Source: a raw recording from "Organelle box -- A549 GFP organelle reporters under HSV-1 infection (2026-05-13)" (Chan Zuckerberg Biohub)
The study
Live A549 human lung adenocarcinoma cells, each well carrying one GFP-tagged organelle marker, were left uninfected or given mCherry-tagged herpes simplex virus 1 at MOI 3 and imaged by spinning-disk confocal every 3 h.

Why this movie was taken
It is one field of the uninfected control (well A3; 9 fields with this marker), for comparison with 16 infected fields in well B3. It was not chosen for what it shows and may be uneventful. Top left: GFP-LAMP1, a lysosome marker, as a maximum projection that may not span the cells' whole depth. Top right: label-free phase reconstructed from brightfield, one plane. Bottom left: the viral mCherry channel, one plane; no virus was added to this well. Bottom right: Hoechst (DNA), one plane. There are 8 frames, at 0 to 21 h after virus was added to the infected wells; 0.352 µm per pixel. Fluorescence is shown at fixed contrast with gamma 0.7, and the brightest parts can saturate. Bleaching, drift and focus are uncorrected. Cells can move, divide or detach unseen between frames. Fields of one well may overlap and are not independent replicates.

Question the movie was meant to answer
Without virus, how do the LAMP1 signal, cell shape, cell number and nuclei look over 21 h, and do they change?

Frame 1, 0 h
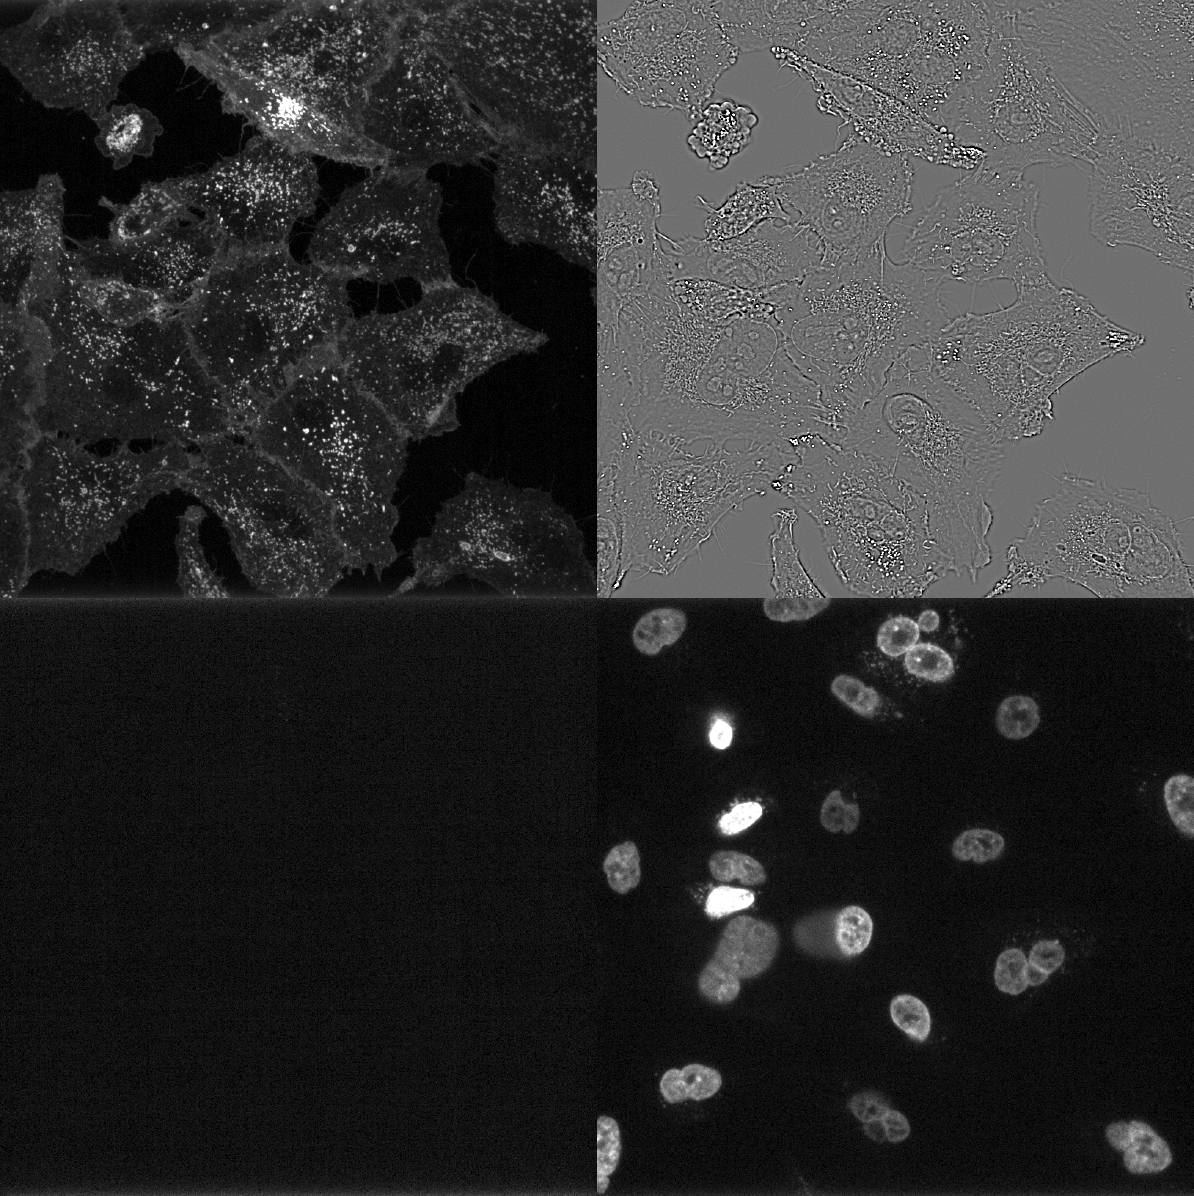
These A549 cells are lung adenocarcinoma cells growing as a spread, not quite confluent sheet, with about a fifth of the field still open. GFP-LAMP1 marks the membrane of their late endosomes and lysosomes, the acidic compartments that digest endocytosed and autophagic cargo and that motors move along microtubules between periphery and cell centre. With no virus added, the series asks how these cells behave by themselves over 21 h; the dark viral mCherry channel fits.

Most cells look well attached, flat and polygonal, with thin edge projections reaching into the gaps. Their lysosomes are many separate puncta spread through the cytoplasm, and one spindle-shaped cell packs them into a dense cluster beside its nucleus. Fainter LAMP1 outlines the cell borders, probably tagged protein at the plasma membrane through overexpression or lysosome exocytosis.

The population is not uniform. One small cell has rounded and blebbed around a compact, very Hoechst-bright nucleus. This could be early apoptosis or reversible blebbing of a loosely attached living cell; the nucleus is a single body, not fragments, and one frame cannot decide. Two narrow, granular cells also have intensely bright nuclei, suggesting condensed chromatin or greater dye uptake. Many other nuclei are lobed or split into several bodies, some with small satellites resembling micronuclei, consistent with the chromosomal instability of a cancer line. Hoechst specks around several nuclei may be dye trapped in lysosomes. All this heterogeneity exists without virus.

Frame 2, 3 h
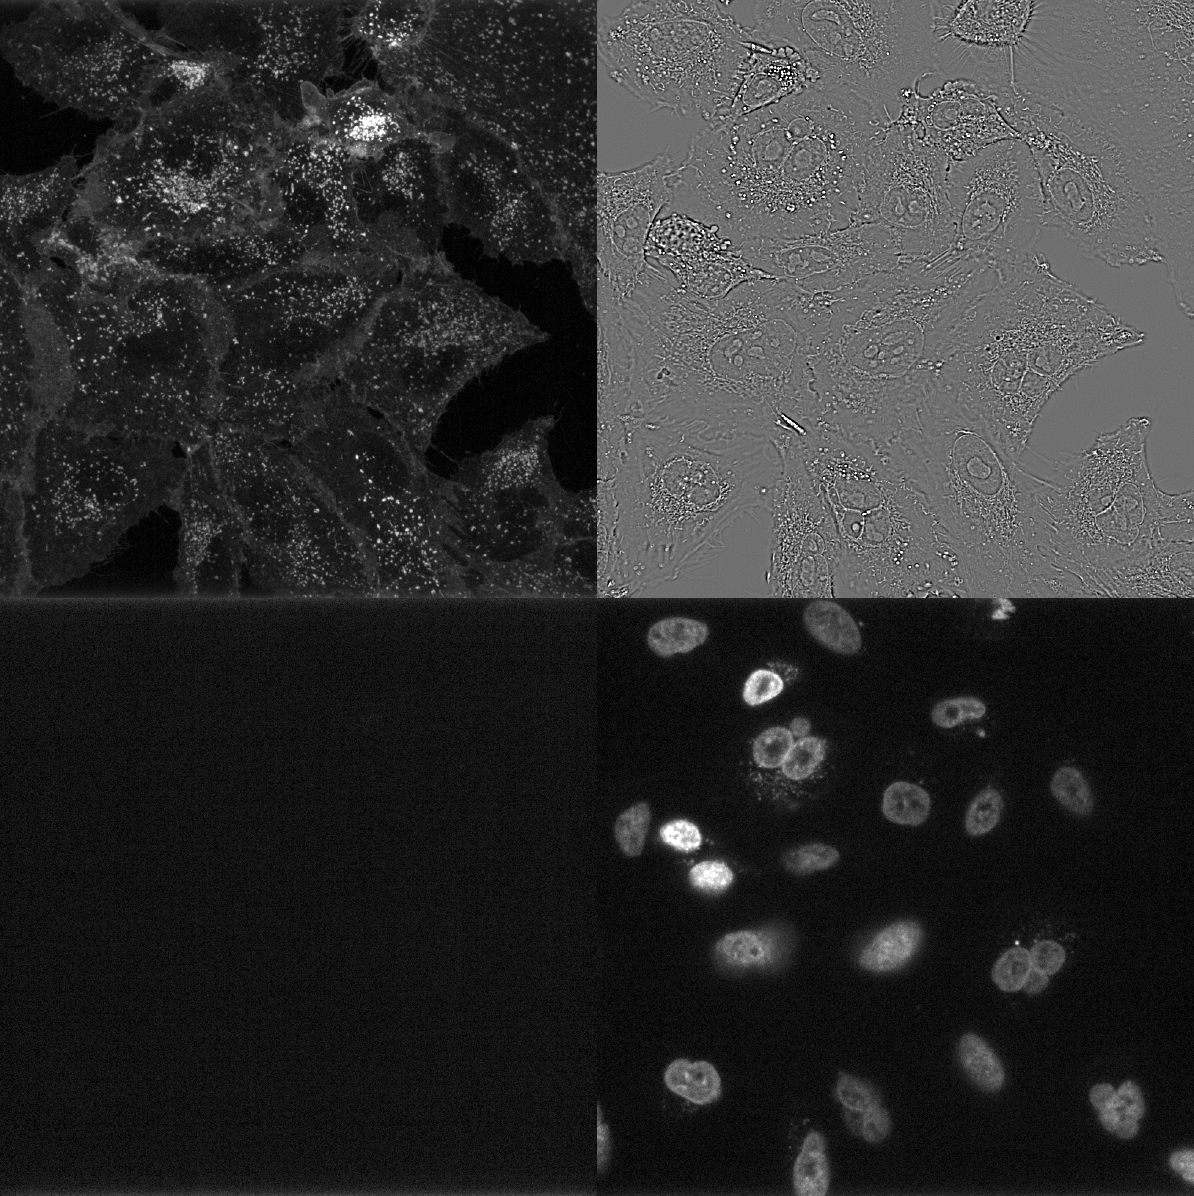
The A549 sheet rearranges itself mainly by cell migration, filling much of the open space between its upper and central cells; the open area halves, from about 20% to 10% of the field. The binucleate cell with the small satellite nucleus travels roughly 55 µm, while the cell with the three-part nucleus stays put, so this is not stage drift. The spindle-shaped cell shortens and moves but keeps its tight lysosome cluster. Elsewhere LAMP1 remains in dispersed puncta, so lysosomal organisation survives the movement.

The rounded, blebbed cell is no longer there, but a spread cell nearby has a bright nucleus with visible internal structure. If it is the same cell, it was probably re-spreading rather than dying. The two other bright-nucleus cells probably persist, now close together, each with an intact nucleus, which argues against death. Their Hoechst is somewhat weaker, but nuclei across the field dim too, so this does not show that their chromatin has loosened.

At the upper edge, a contracted cell on retraction fibres holds clumped, irregular DNA, probably in mitosis, though the field cuts it off.

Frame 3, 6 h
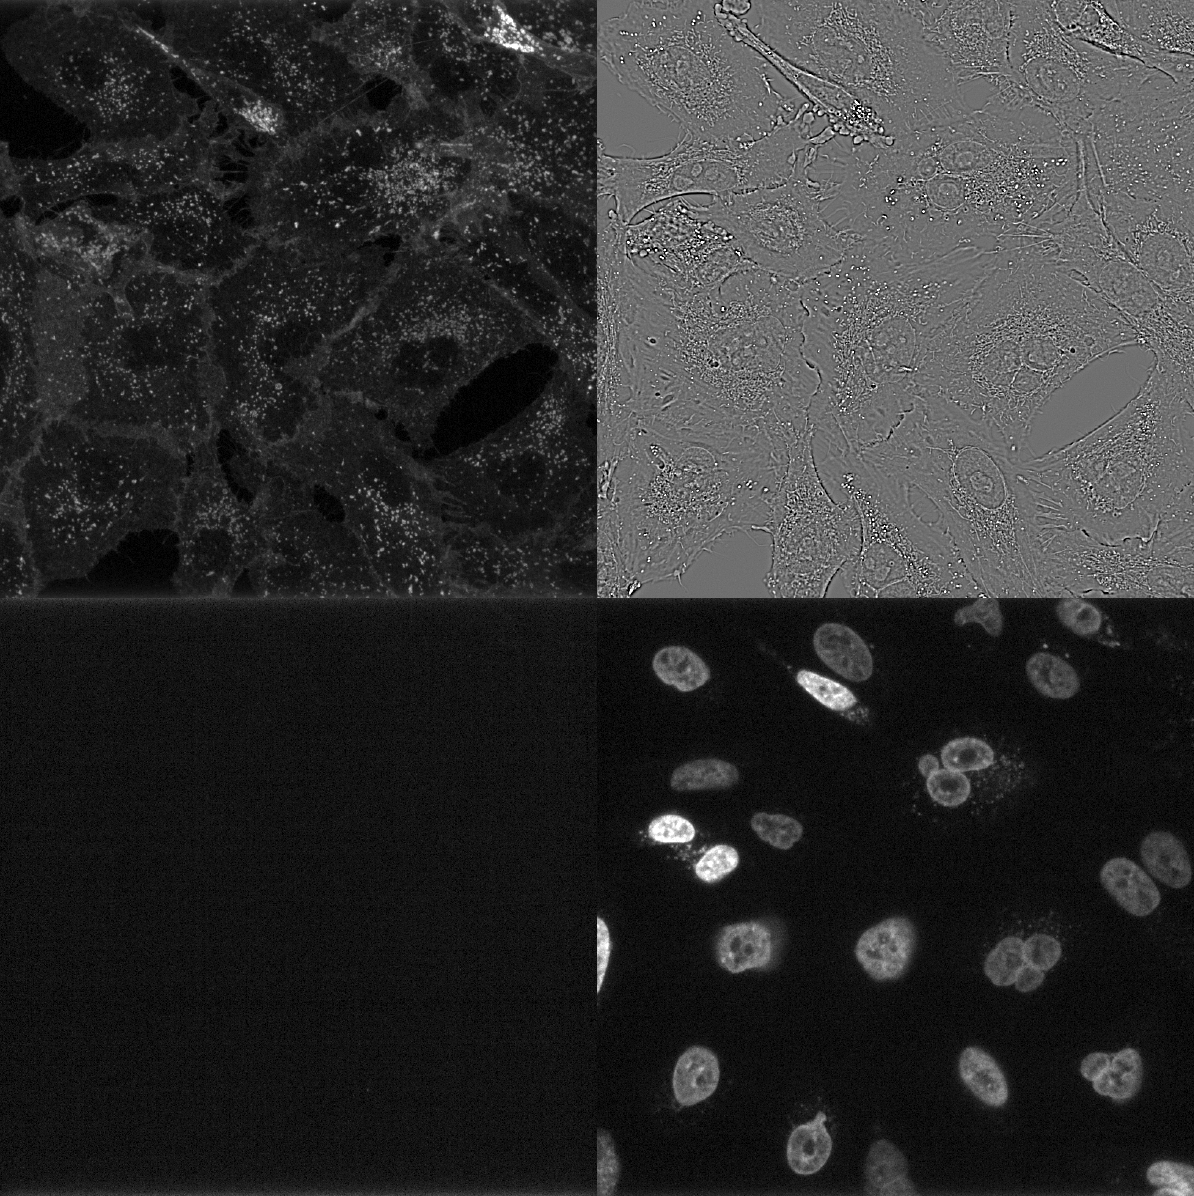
The A549 cells keep crawling and spreading, and their sheet seals most of the right-hand gap down to a small oval hole with a smooth concave rim; only about 5% of the field is now open. The binucleate cell with the satellite nucleus covers about another 60 µm, roughly 20 µm/h, while the cell with the three-part nucleus again stays put.

The presumed re-spread bright-nucleus cell now has a long thin tail and an elongated nucleus, with its LAMP1 cluster on the side opposite the tail. It appears polarised and motile, not dying. Hoechst specks coincide with this cluster and with the LAMP1-rich area of the binucleate cell, supporting dye trapped in lysosomes. The other two bright nuclei persist.

Where the possible mitotic cell was, a spread cell has a single lobed nucleus; I cannot link the two, so division remains unconfirmed. Nuclear number is about unchanged. LAMP1 remains mostly dispersed puncta, but these and the diffuse LAMP1 are both about a quarter dimmer than at 0 h. Such a parallel fall would suit bleaching, and does not show lysosome loss.

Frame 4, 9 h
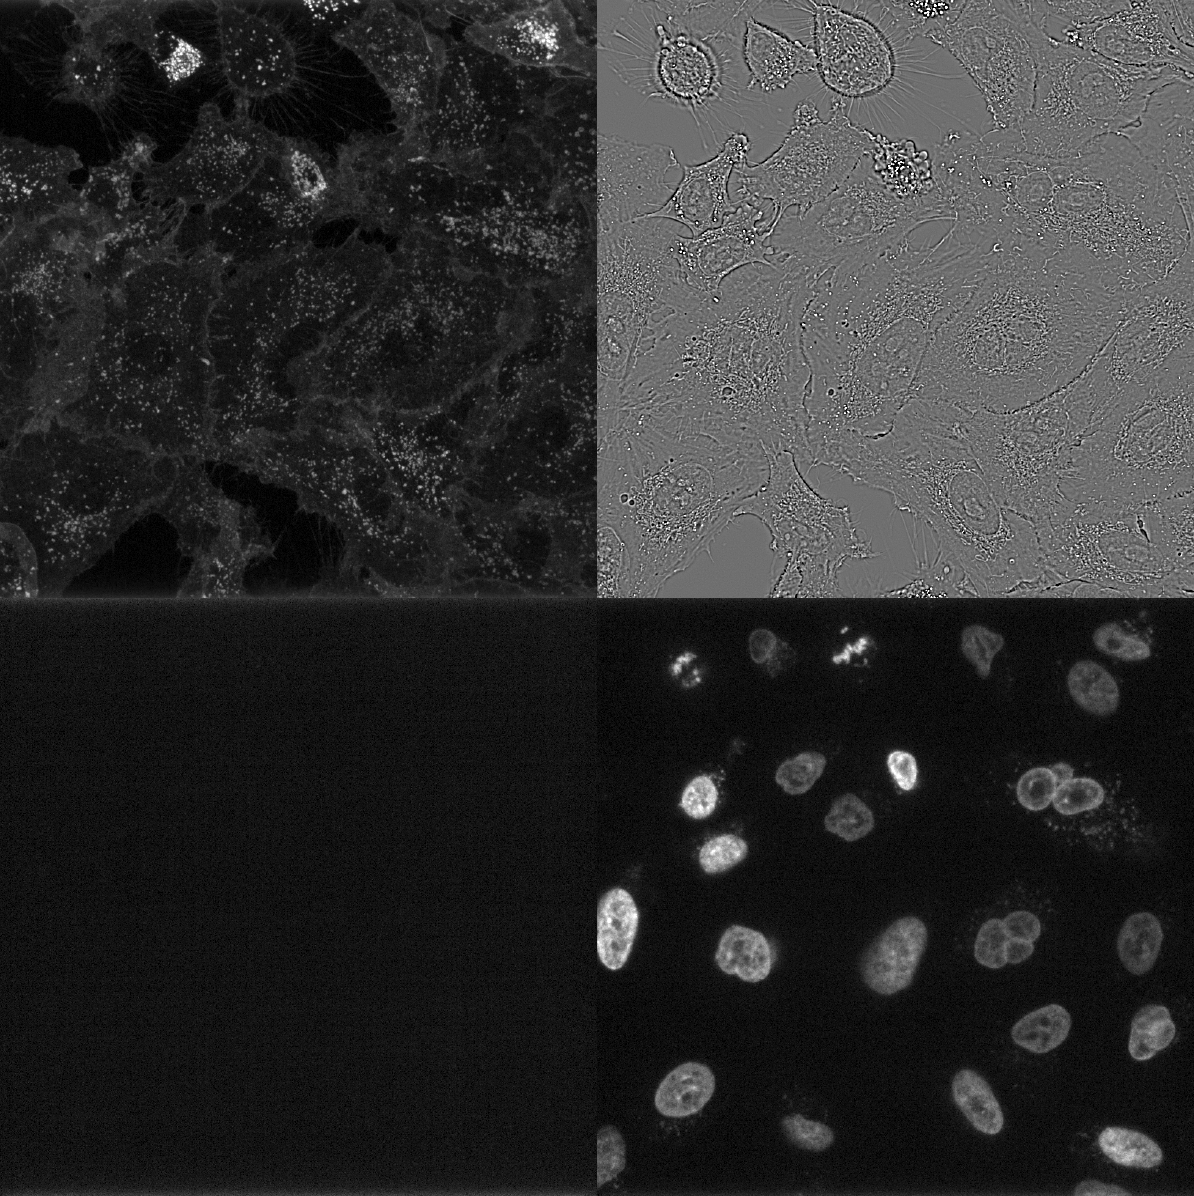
Two A549 cells enter mitosis at the upper edge. The interphase nuclei that stood there at 6 h are replaced, almost in place, by strongly condensed chromosomes, while their flat cells round up on radiating retraction fibres. One holds scattered chromosome clumps, as in prometaphase; the other has an irregular plate with outlying chromosomes, perhaps misaligned, though one plane cannot settle this. Their LAMP1 puncta remain separate inside the rounded bodies, and fainter LAMP1 outlines the fibres. Rounding helps open a large gap there, and a contracted cell with densely packed lysosomes sits between them. No separated daughters are visible yet.

Elsewhere, spreading cells close the oval hole, while a lower gap widens. The binucleate cell moves about 35 µm, slower than before.

The tailed bright-nucleus cell has probably lost its tail and contracted into a blebbed body, its LAMP1 clustered by a compact, uncondensed-looking nucleus. Being polarised and motile does not exclude stress: it may alternate between spreading and blebbing, or now be dying.

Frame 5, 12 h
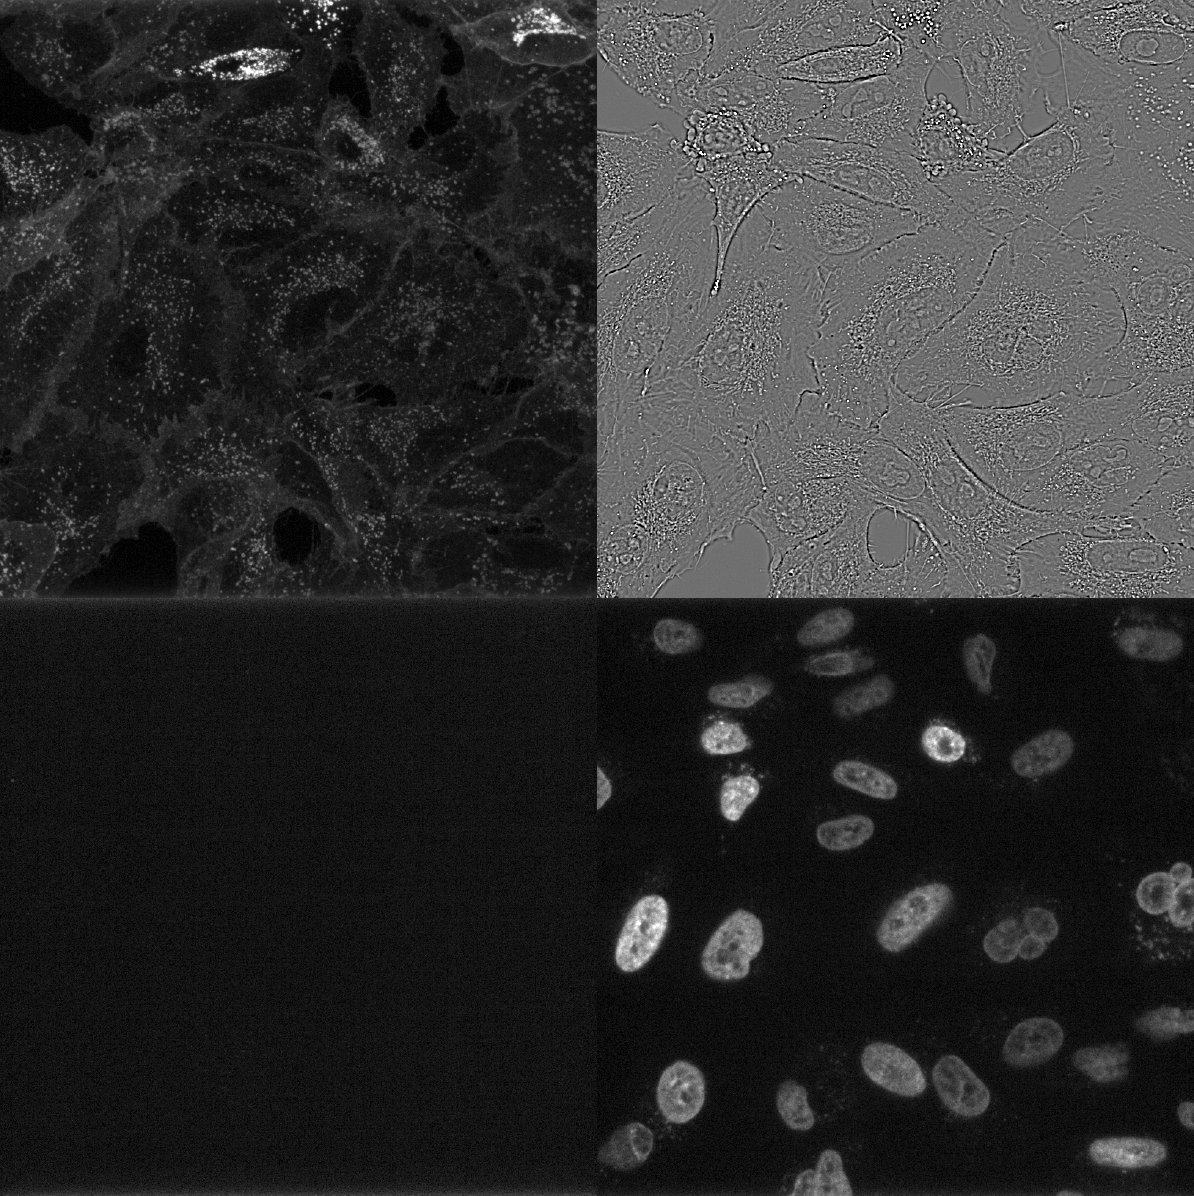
Both mitoses seen at 9 h have very probably been completed. Where each rounded cell stood, two flat, spread cells now carry smooth oval nuclei with decondensed chromatin. These presumed daughters' nuclei measure about 140 to 175 µm², against roughly 260 µm² for the mothers at 6 h, and each pair's summed Hoechst nearly equals its mother's, as expected when one replicated genome is shared between two early G1 cells. Neither pair shows an obvious micronucleus, so the outlying chromosomes were probably still congressing. LAMP1 puncta are dispersed in both pairs, implying that each daughter inherited separate lysosomes. The contracted cell between them spreads into a spindle but keeps its dense lysosome cluster.

Respreading and migration largely close the upper gap, while the lower ones shrink. Nuclei rise from about 25 to 30 cells' worth, from these divisions plus arrivals or unseen divisions. The binucleate cell moves about 55 µm to the field's edge.

The blebbed bright-nucleus cell now has a larger, rounder nucleus and looser LAMP1, arguing against death. One of the other two bright-nucleus cells now blebs strongly, its neighbour extends a tail, so this subgroup probably shares unstable, reversible shape changes.

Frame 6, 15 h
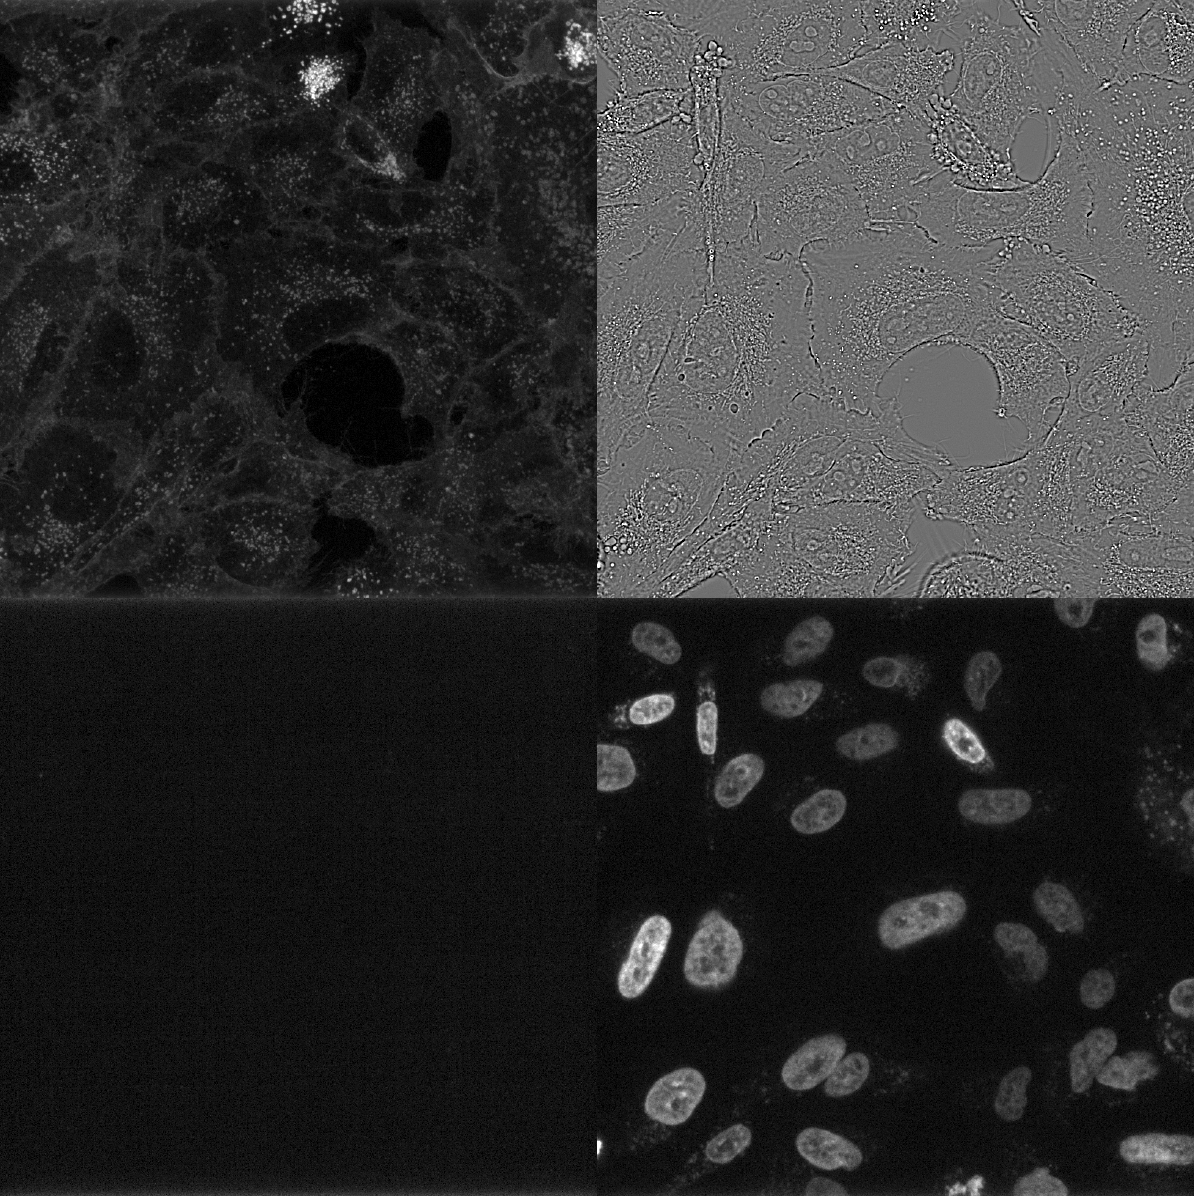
The large A549 cell with the multi-part nucleus has probably divided unseen. Its cluster of nuclear bodies is gone, and two cells with similarly dim nuclei, one oval and one two-lobed, occupy its former territory beside a new round gap. Their summed Hoechst about equals the mother's, so an ordinary two-way division would be enough. A third small, round, dim nucleus lies close by. Three daughters would suit a multipolar mitosis, as extra centrosomes can cause, but adding it overshoots the mother's Hoechst by almost a third, so it may be a neighbour; one plane cannot settle this. Faint LAMP1 threads cross the gap, like retraction fibres left when a cell rounds up, yet contraction plus neighbours moving in could look the same.

The spindle cell spreads, and its lysosomes gather in one compact cluster beside its nucleus. Hoechst specks coincide with it, again supporting dye trapped in lysosomes. Elsewhere LAMP1 stays in dispersed puncta, now less than half as bright as at 0 h, while diffuse LAMP1 has held since 6 h.

The three bright-nucleus cells probably persist: one becomes a thin, long-tailed spindle, another flattens, and the third elongates, so their shapes remain reversible. At the lower edge, a rounded cell with clumped, bright DNA is possibly mitotic. Nuclei rise to about 35, including some newly in view.

